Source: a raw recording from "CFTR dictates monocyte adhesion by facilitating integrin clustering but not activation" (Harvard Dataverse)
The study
The authors ask how CFTR, the channel mutated in cystic fibrosis, affects monocyte adhesion and the integrins involved. Flow-chamber recordings were made on three experiment days, with or without the chemokine CCL2 and with 0, 10 or 50 µM CFTR inhibitor.

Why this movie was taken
It is one of many short fields from the adhesion assay, here with no CCL2 (inferred from the folder label NA, 'Vehicle' in the sheets) and no inhibitor. 'Adherence' names the assay, not the behaviour of each cell. The monocytes' source is not recorded for this assay; other folders use human blood monocytes. The sheets label the run '5P10I'; the paper describes a chamber coated with P-selectin and ICAM-1. Transmitted light with DIC-like relief; no fluorescence, and integrins are not labelled. Dark bands at top or bottom appear to be channel walls. Flow runs right to left (inferred). 512 x 512 px, about 0.97 µm per pixel (inferred); 30 raw frames, 0.1 s apart (inferred), 0 to 2.9 s, fixed contrast, no registration or shading correction. Shear stress and time since perfusion began are unknown; cell density varies between fields.

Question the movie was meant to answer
Under flow, without CCL2 or inhibitor, which monocytes move, which stay in place, and how far do they travel in about 3 s?

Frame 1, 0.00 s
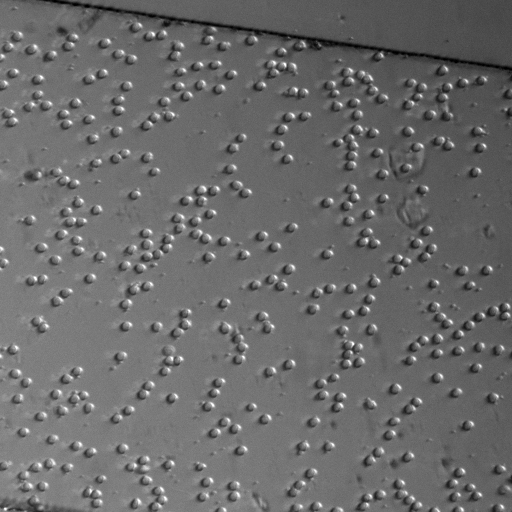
Monocytes lie on an artificial vessel wall, a flow-chamber floor reported to carry P-selectin and ICAM-1. In inflamed vessels, P-selectin catches PSGL-1 on monocyte microvilli; these bonds form and break fast, so a cell pushed by flow rolls or moves in steps. Firm arrest needs β2 integrins such as LFA-1 and Mac-1 to bind ICAM-1. CCL2, acting through CCR2, normally switches them to high affinity. Here CCL2 is absent and CFTR is uninhibited, so this run tests the baseline: how well selectin bonds, plus whatever integrin activity the cells already have, hold them against flow.

Several hundred cells, roughly 10 µm across, already populate the floor. Nearly all are round and sharply focused in one plane, with no obvious spreading or polarised shape, as expected of cells that are rolling, recently arrested or merely settled. Many sit in short chains and small groups, possibly because held cells capture or slow those arriving behind them, though chance contact at this density could also contribute. One paler, flatter-looking cell beside a pair in the lower left part of the channel is probably out of the focal plane, perhaps above the floor. A single frame cannot separate rolling from arrest; displacement over the next 3 s will.

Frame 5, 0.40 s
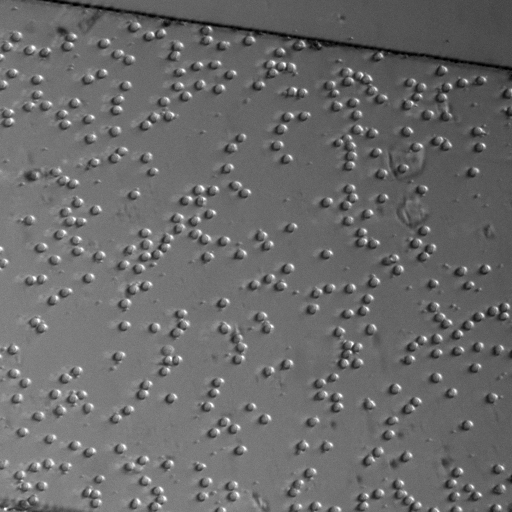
Monocytes are mostly held, but many creep downstream with flow, and a few advance in abrupt steps. Most shift about 2 µm or less in 0.4 s, and the typical cell under 1 µm, while fixed floor features stay put, so the drift belongs to the cells. Mid-channel, one cell of a pair advances about 7 µm, fastest between 0.1 and 0.2 s, while its neighbours move far less. The top cell of a trio moves about 5 µm, with a 3 µm step between 0.2 and 0.3 s. In another trio just upstream, two cells blur and shift about 10 µm together while the third stays, one ending paler, perhaps tilted or briefly lifted off the floor.

Unsynchronised pauses and jumps fit random rupture of a few P-selectin–PSGL-1 bonds, with new bonds catching the cell. Some integrin–ICAM-1 bonding could contribute, but 0.4 s is too short to call slow cells arrested. The pale cell from the first note moves less than 1 µm, so it is tethered or resting on neighbours, not carried freely above the floor.

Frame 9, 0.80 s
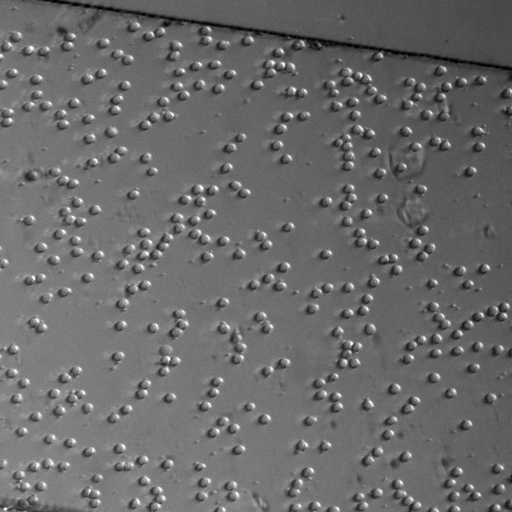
Monocytes continue to creep downstream, as expected of slow rolling on transient bonds, and their speeds now separate. Most drift by roughly 1–2 µm or less in 0.4 s, while a minority go several times farther. In the left part of the channel, one cell leaves its upstream neighbour and advances about 5–6 µm, moving in every frame but fastest at the start. Lower down, another stays nearly still until 0.6 s, then slips about 5 µm. Its near-neighbours barely shift, so flow alone does not set these speeds; each cell's bonds probably do, with fast cells having fewer P-selectin–PSGL-1 bonds, or shorter-lived ones.

Neighbours also come apart. Near the lower wall, one member of a trio is pale at 0.4 s, as if losing its grip. By 0.5–0.6 s it has gone from that place and two cells overlap farther downstream: it either passed its downstream partner or pushed that partner on. The third member stays behind. Contact therefore does not reliably hold cells together. The pale cell creeps about 2 µm, consistent with tethering. The slowest cells could have some integrin–ICAM-1 bonding, but slow selectin rolling would look the same.

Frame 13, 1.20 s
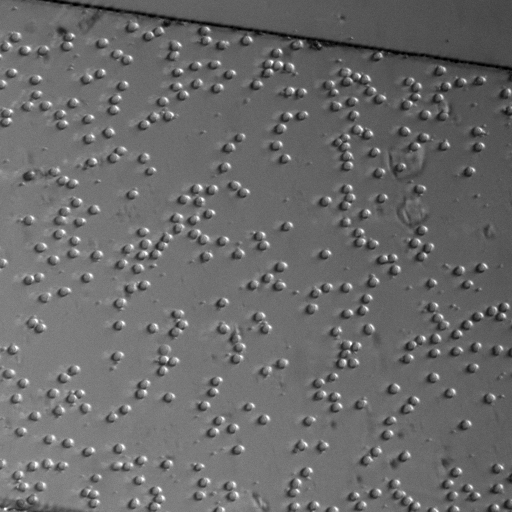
Monocytes continue to creep slowly under flow, with occasional longer slips. Most move only about 1 µm downstream in 0.4 s, and fixed marks on the floor stay put. Toward the upper wall, one cell leaves its upstream partner after 0.9 s, smears at 1.0 s, travels about 11 µm and ends against the next monocyte downstream. In the left part of the channel, a cell in a small group separates from its neighbour and slips about 7–8 µm, nearly all of it between 1.1 and 1.2 s, while the others shift little. A lone cell in the lower right part advances about 5–6 µm, so slipping does not require a partner.

These cells probably lost several P-selectin–PSGL-1 bonds before new ones formed. The first ends in contact with another cell, so crowding could also have slowed it, which would help chains persist even as members exchange.

The pale cell creeps another 1–2 µm, gradually rather than in one jump, and still looks tethered. The slow majority could be rolling or held partly by integrins. Slow movement alone does not show firm arrest.

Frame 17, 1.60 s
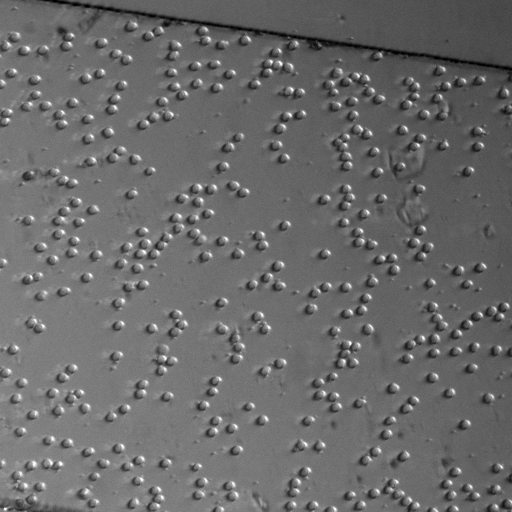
Monocytes are being let go and recaptured by the floor itself. In the upper left part of the channel, one cell holds until about 1.3 s, slips about 8 µm downstream, blurring on the way, then is sharp and nearly still from 1.5 s. It stops clear of any downstream neighbour, so crowding is not needed to brake a slip, although it could still have slowed the earlier cell. New P-selectin–PSGL-1 bonds are the likeliest brake.

Two cells nearer the upper wall also blur and advance 6–8 µm, one early in the interval and the other only after 1.4 s. Near the lower wall, one cell leaves its neighbour and travels about 12 µm. The blur could be motion during exposure or a brief lift as few bonds remain.

Most cells again creep about 2 µm or less. The pale cell moves with its group at the same pace, so it may be held partly by those neighbours. Such ready recapture favours slow rolling, but integrin-held cells could be among the slowest.

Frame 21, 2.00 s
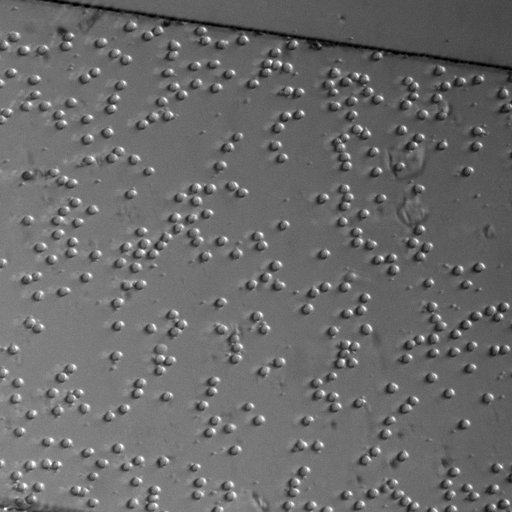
A monocyte's hold on the floor can fail almost completely, not just slip. In the right half of the channel, one cell creeps only about 2–3 µm until 1.9 s, then within 0.1 s appears about 18 µm downstream, pale and smeared beside a neighbour that stays put. It covers in one frame more than twenty times what a typical cell moves in 0.4 s, so it has probably lost most or all of its P-selectin–PSGL-1 bonds. In neutrophils rolling on P-selectin, breakage of even one load-bearing membrane tether makes the cell jump forward (PMC4928115), so a broken tether, which transmitted light might not show, could have released this one. A faint streak trails back along its path, as fast motion during the exposure would leave, perhaps with a slight lift. One frame cannot show whether it has stopped, so recapture is unproven.

Other cells are still caught. At the upstream edge, one advances about 5 µm between 1.7 and 1.8 s, meets a neighbour and then slows to its pace, consistent with crowding as a brake. Mid-channel, a cell that was sharp at 1.6 s defocuses at 1.7 s, shifts about 4 µm and is sharp again by 1.8 s, probably lifting slightly and settling back onto the floor.

Most cells again creep about 2 µm or less. The abrupt release shows that slow creep does not prove secure integrin-mediated arrest.

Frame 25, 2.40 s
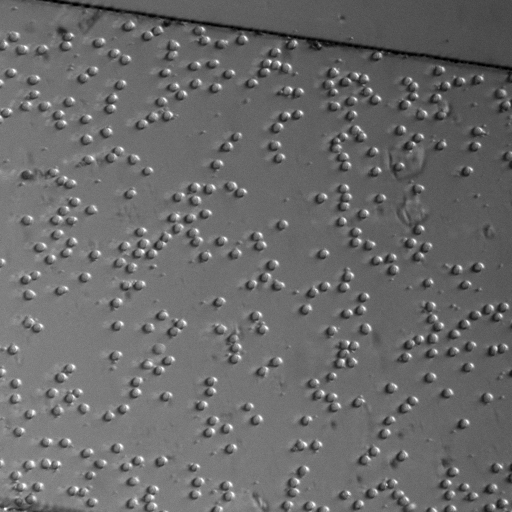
Monocytes can complete a release–recapture cycle within 0.2 s. The cell that smeared at 2.00 s is sharp by 2.10 s beside its neighbour, only about 1 µm farther on, and then only creeps, so recapture is now visible, though the neighbour may have helped brake it.

Three new slips occur in the left part of the channel. One cell slips about 9 µm, mostly between 2.1 and 2.2 s. The top cell of a trio holds until about 2.1 s, blurs at 2.3 s and slips about 9 µm in all. The pale cell's neighbour defocuses at 2.3 s with little travel, then at 2.4 s appears about 10 µm downstream and slightly to the side, still not sharp. Blur before displacement suggests that this cell tilted or lifted as its last P-selectin–PSGL-1 bonds failed, rather than motion blur alone. Being still out of focus, it may not yet be recaptured.

The pale cell shifts only about 1–2 µm and now touches no visible neighbour, which weakens the earlier idea that neighbours held it; a floor tether is likelier. Most cells still creep 2 µm or less, so integrin contribution remains unresolved.

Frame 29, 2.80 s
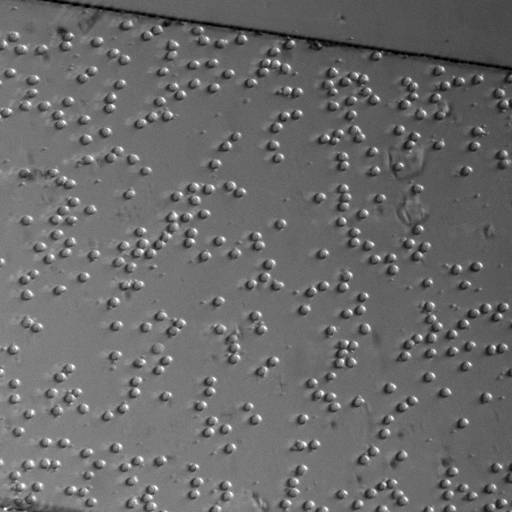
Monocytes that lose their hold are mostly caught again, so nearly all stay on the floor; quick renewal of local bonds is the likeliest reason. Mid-channel, the lower cell of a pair holds until 2.6 s, blurs at 2.7 s, and is sharp again at 2.8 s about 7 µm downstream, beneath its partner. In a cluster just right of centre, a large cell blurs at 2.6 s and by 2.7 s is sharp about 12 µm away. It has swung around a smaller neighbour that barely moves, judging by their sizes, so it was not pushing that neighbour on; contact with it may even have served as a pivot. The cell that broke away from the pale cell is still blurred at 2.5 s, travels another 5 µm or so, and sharpens at 2.6 s. Its release therefore lasted about 0.3 s, so capture is not always immediate.

The repeated sequence of hold, blur and refocus fits the loss of load-bearing P-selectin–PSGL-1 bonds, then rebinding. The pale cell moves only about 1 µm, still tethered.

Most cells again creep 2 µm or less, below about 5 µm/s, and none visibly spreads. Without CCL2, slow selectin rolling with occasional slips best explains this field, though some integrin–ICAM-1 bonding may slow the least mobile cells.

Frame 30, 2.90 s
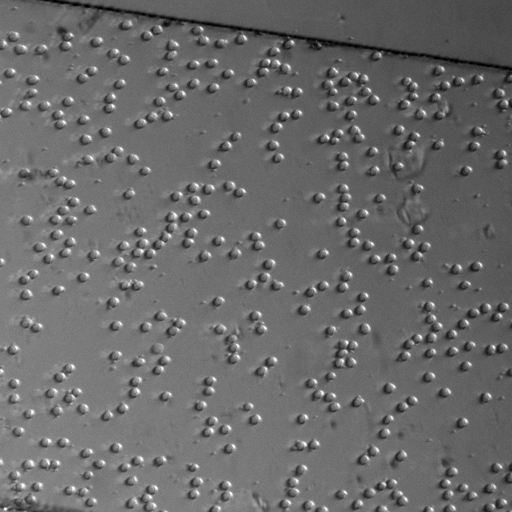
Monocytes hold on their bonds through this last 0.1 s. No cell makes a long slip, so the cells caught by 2.80 s have not run on, and their recapture lasts at least one more frame. Most cells shift by less than about 1 µm, and a few creep up to about 2 µm. In one pair in the left half of the channel, the upstream cell advances about 2 µm while its partner moves far less, again pointing to each cell's own attachments. The pale cell does not measurably move. Such a quiet moment fits random, unsynchronised bond failure and is too short to show firmer adhesion.

Over 2.9 s, most cells crept only slightly, while a minority slipped roughly 5–20 µm and were usually caught. P-selectin–PSGL-1 bonding probably explains this, but without integrin labelling or blocking, baseline integrin–ICAM-1 bonds or nonspecific sticking could also hold the slowest cells. Stillness here therefore does not establish integrin-mediated arrest.

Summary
Monocytes balance flow against short-lived bonds to the coated floor. P-selectin–PSGL-1 bonding probably dominates, because these bonds form and break fast. At 0.00 s, several hundred round cells populated the floor. From 0.40 s, most crept downstream, while individual cells paused and slipped independently of their neighbours. At 1.60 s, a cell that had slipped stopped clear of any downstream neighbour, so the floor itself can brake a cell. Between 1.90 and 2.00 s, one monocyte jumped about 18 µm, then was sharp and creeping by 2.10 s. Another, loosened at 2.30 s, stayed blurred until 2.50 s before refocusing, so capture can take 0.1–0.3 s. Blurring fits fast motion, and sometimes tilting or lifting, as load-bearing bonds fail before new ones catch the cell. No long slip occurred from 2.80 to 2.90 s, and no cell visibly spread. The field therefore stayed densely occupied through repeated loss and renewal of attachment rather than permanent anchoring. Resting integrin activity may help hold the slowest cells: in neutrophils, P-selectin engagement itself activates β2 integrins near the bond within a second (PMC9692129).

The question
The movie answers this largely. Among about 335 cells followed from 0.00 to 2.90 s, nearly all move: the median travels about 7 µm downstream and half travel 5–9 µm, about 2–3 µm/s. About 14% travel 10–15 µm and 4% farther, mostly up to 30 µm, helped by slips such as those at 0.80, 1.60 and 2.40 s; roughly one cell in twelve makes an abrupt slip. Cells touching a neighbour travel as far as lone ones, so crowding is not the main brake. Only about 3% move less than 2 µm. Two show no measurable shift, one near the downstream edge and one near the upstream edge, while fixed floor marks confirm a stable view. Identities are uncertain for a few crowded cells near the lower wall. Two other fields without CCL2 from the same day look alike (medians about 5 and 7 µm), whereas in two fields with CCL2 roughly 70–95% of cells move less than 2 µm. Slow rolling, with little firm arrest, therefore fits the state without chemokine. Shear was not recorded, 2.9 s is short and integrins are unlabelled, so neither integrin involvement nor CFTR's effect can be judged from this run alone.

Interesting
1. Both immobile cells have specks attached or beside them. Membrane tethers, bound platelets or debris might strengthen attachment. Yet the cell that jumped near 2.00 s also carries a speck and moves about 27 µm in all, and an irregular cell in the lower right half moves about 12 µm, so specks do not reliably hold a cell. Confidence is low; test with membrane and CD41 labels, scoring shape without knowing speed.

2. One monocyte in the lower left part travels about 30 µm, with long advances before 0.80 s and again between 1.60 and 2.40 s. Across the field, cells that go far in the first half tend only weakly to go far in the second (rank correlation about 0.3), and at most three slip abruptly twice, close to what chance could give. Persistently weak binders, perhaps with less PSGL-1 or fewer microvilli, are possible but not shown. Test with longer tracking and PSGL-1 staining of the same cells.

3. The pale cell creeps about 11 µm, at 4 µm/s or so without a jump, far slower than the jump near 2.00 s (about 180 µm/s). It is probably tethered while partly off the floor, though it could instead be a flatter or damaged cell. Confidence is moderate for attachment, low for its height; test with focal stacks and a viability dye.

